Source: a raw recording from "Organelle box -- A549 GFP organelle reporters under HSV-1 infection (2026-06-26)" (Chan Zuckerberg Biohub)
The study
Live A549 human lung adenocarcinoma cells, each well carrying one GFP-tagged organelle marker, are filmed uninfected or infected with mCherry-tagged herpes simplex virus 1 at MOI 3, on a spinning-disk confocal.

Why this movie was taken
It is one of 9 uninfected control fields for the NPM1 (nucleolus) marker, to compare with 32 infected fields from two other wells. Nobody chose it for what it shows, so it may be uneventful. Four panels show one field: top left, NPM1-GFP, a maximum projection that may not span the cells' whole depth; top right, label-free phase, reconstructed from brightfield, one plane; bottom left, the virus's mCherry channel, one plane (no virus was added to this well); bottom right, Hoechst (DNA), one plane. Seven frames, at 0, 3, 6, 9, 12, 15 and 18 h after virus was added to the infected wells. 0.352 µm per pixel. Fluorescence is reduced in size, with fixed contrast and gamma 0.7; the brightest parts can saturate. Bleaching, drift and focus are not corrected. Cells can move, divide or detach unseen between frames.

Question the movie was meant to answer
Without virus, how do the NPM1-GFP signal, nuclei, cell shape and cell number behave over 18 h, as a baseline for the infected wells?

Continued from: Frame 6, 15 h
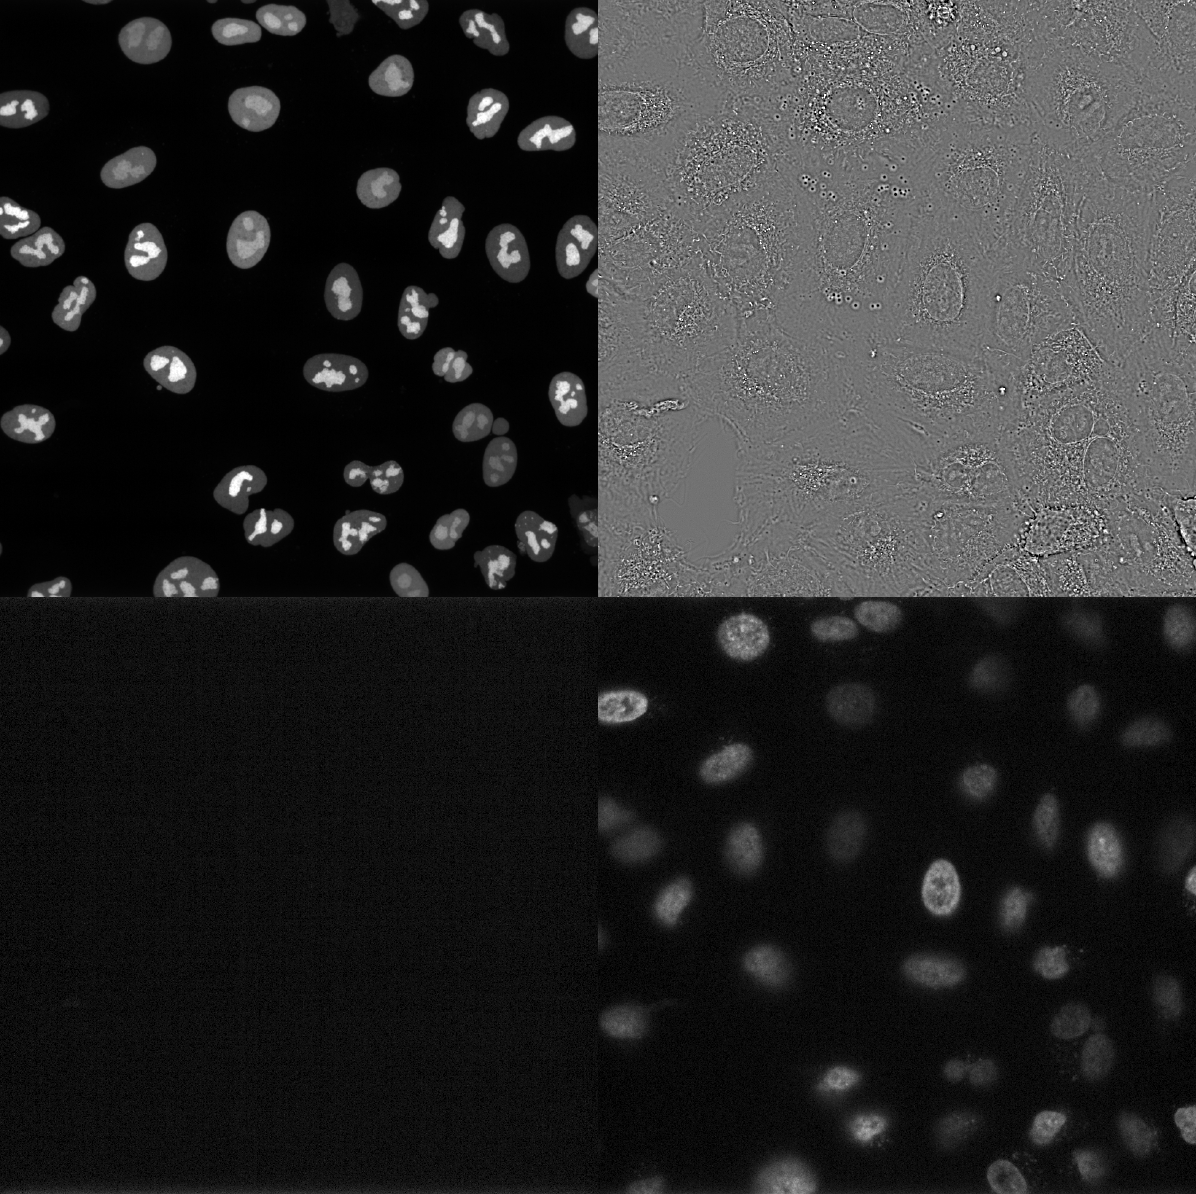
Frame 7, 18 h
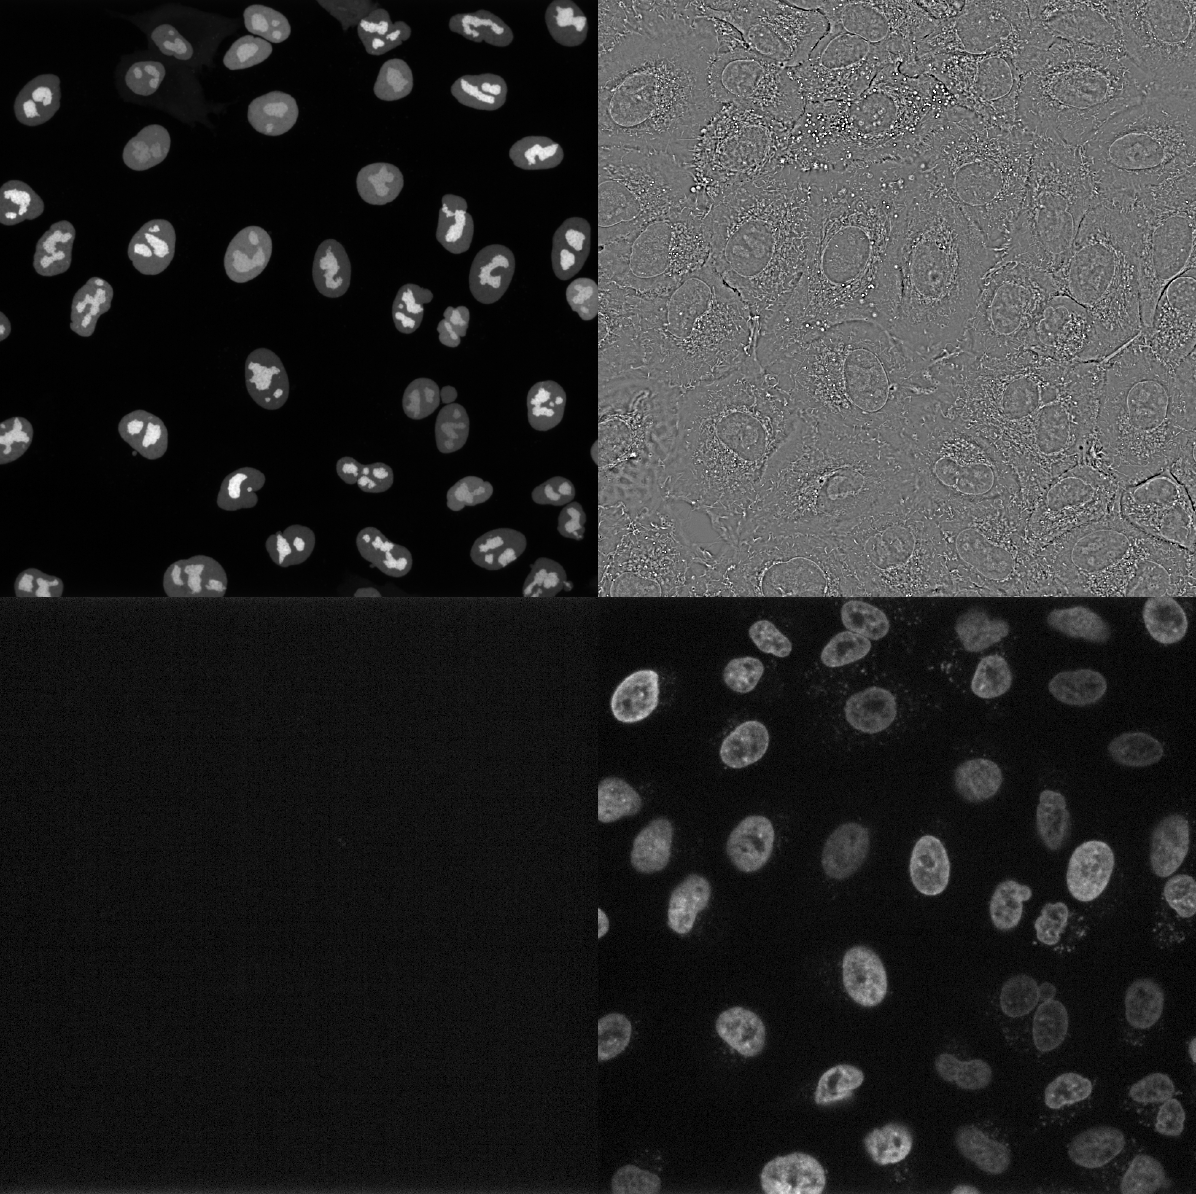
The cells keep cycling to the end without virus, while recent daughters finish rebuilding their nucleoli. Near the upper edge, one cell has probably divided: its large, weak-nucleolus, Hoechst-bright nucleus is replaced by two small nuclei sharing a surround of faint cytoplasmic NPM1, so reimport is incomplete and they are probably in early G1. Their nucleoli are also weak, like the mother's. A cell cut by the lower edge has faint cytoplasmic NPM1 too.

The daughters near the lower corner have largely cleared their specks into solid nucleoli. The dumbbell nucleus stays joined at its waist, so its shape defect has outlasted nucleolar assembly. The presumed daughters flanking the micronucleated cell remain weak-type, which supports inheritance of nucleolar state, though the lineage is inferred. That binucleate cell has not divided in 18 h, but A549 cells commonly need about a day per cycle, and other nuclei also passed the whole movie undivided, so arrest is only one possibility.

Spreading cells have almost closed the gap. mCherry stays at background in the cells, and sharply focused Hoechst shows interphase chromatin throughout nuclei, without marginalization. The uninfected baseline therefore includes migration, division, lobed nuclei and temporary cytoplasmic NPM1, none of which alone indicates infection.

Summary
These A549 cells move, grow and divide without virus, taking nucleoli apart and rebuilding them each cycle. In interphase, NPM1 concentrates in lobed nucleoli, the sites of ribosome assembly. Nucleolar contrast falls for hours before division: in every presumed mother followed, NPM1 became less concentrated in the nucleolus, and at 12 h one nucleus was mottled before its probable division by 15 h. From other work, mitotic phosphorylation helps detach NPM1 (PMC11312075), and daughters reimport it and gather it through prenucleolar bodies (PMC5023730). The movie fits this: at 6 h a new pair has faint cytoplasmic NPM1 and ragged, speckled nuclear masses, and by 9 h the cytoplasm is clear and the nucleoli are denser. The same rebuilding is seen from 12 to 15 h, and another pair is in early reassembly at 18 h. No condensed chromosomes were caught here, so lineages are inferred, but other uninfected fields of this well show mitotic cells with NPM1 throughout the cell. Open space shrank from about 24% of the field to almost none.

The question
Partly answered. Without virus, interphase nuclei keep nucleolar NPM1: the median nucleolus-to-nucleoplasm ratio was 3.3 at 0 h and 3.7 at 18 h, whereas in one infected field it fell from 2.9 to 1.2. Faint cytoplasmic NPM1 appears mainly in presumed recent daughters (6 to 18 h), and in one small-nucleus cell at 0 h. Chromatin stays spread through the nuclei, without marginalization (clearest at 0, 6 and 18 h). Most cells stay flat. New daughters contract, but so do vesicle-rich cells with intact nuclei (6 and 9 h), which later respread, so contraction alone is not mitosis or infection. I saw no clear death; a contracted NPM1-positive body cut by the upper edge (12 to 18 h) is unexplained. Nuclei in the field rise from roughly 28 to 46, counting those cut by its edge. Division contributes, but so does inward migration, so this is not a growth rate. Nucleolar signal also fell by about 40% in two bright cells that did not divide, perhaps bleaching, so infected wells need this correction. Three-hour gaps and Hoechst defocus (3, 9 and 15 h) limit precise measures. One field cannot show well-to-well variation.

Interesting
1. Several weak-nucleolus cells in the upper and central field have vesicle-rich cytoplasm (0 to 18 h) and appear not to divide; two followed throughout keep a steady ratio near 1.7. They may be stressed or senescent, or a separate clone. The association is moderately sure, the cause is a guess. Other weak-type cells do divide, and inheritance is mixed: most daughters resemble the mother, but one weak mother (ratio about 2) seems to have had brighter daughters (about 3). Test with lipid and lysosome dyes, p21 and EU labelling of new RNA, plus frequent lineage imaging.

2. Misshapen nuclei become commoner from 9 to 15 h, mostly in presumed daughters, and blebs or a dumbbell shape outlast nucleolar rebuilding. Chromosome missegregation is likely. Light with DNA dye is possible: a far-red Hoechst conjugate causes anaphase bridges when illuminated (PMC10509460). Moderately sure of the trend, though lobed nuclei existed at 0 h. Compare unimaged or Hoechst-free wells, and stain γH2AX and centromeres.

3. The binucleate cell keeps an NPM1-positive micronucleus through 18 h without dividing. Persistence is quite sure; arrest is unproven, since 18 h may be less than one cycle. Test with p53/p21 staining, longer imaging, and rDNA FISH with lamin B1 to ask whether the micronucleus can form a nucleolus.

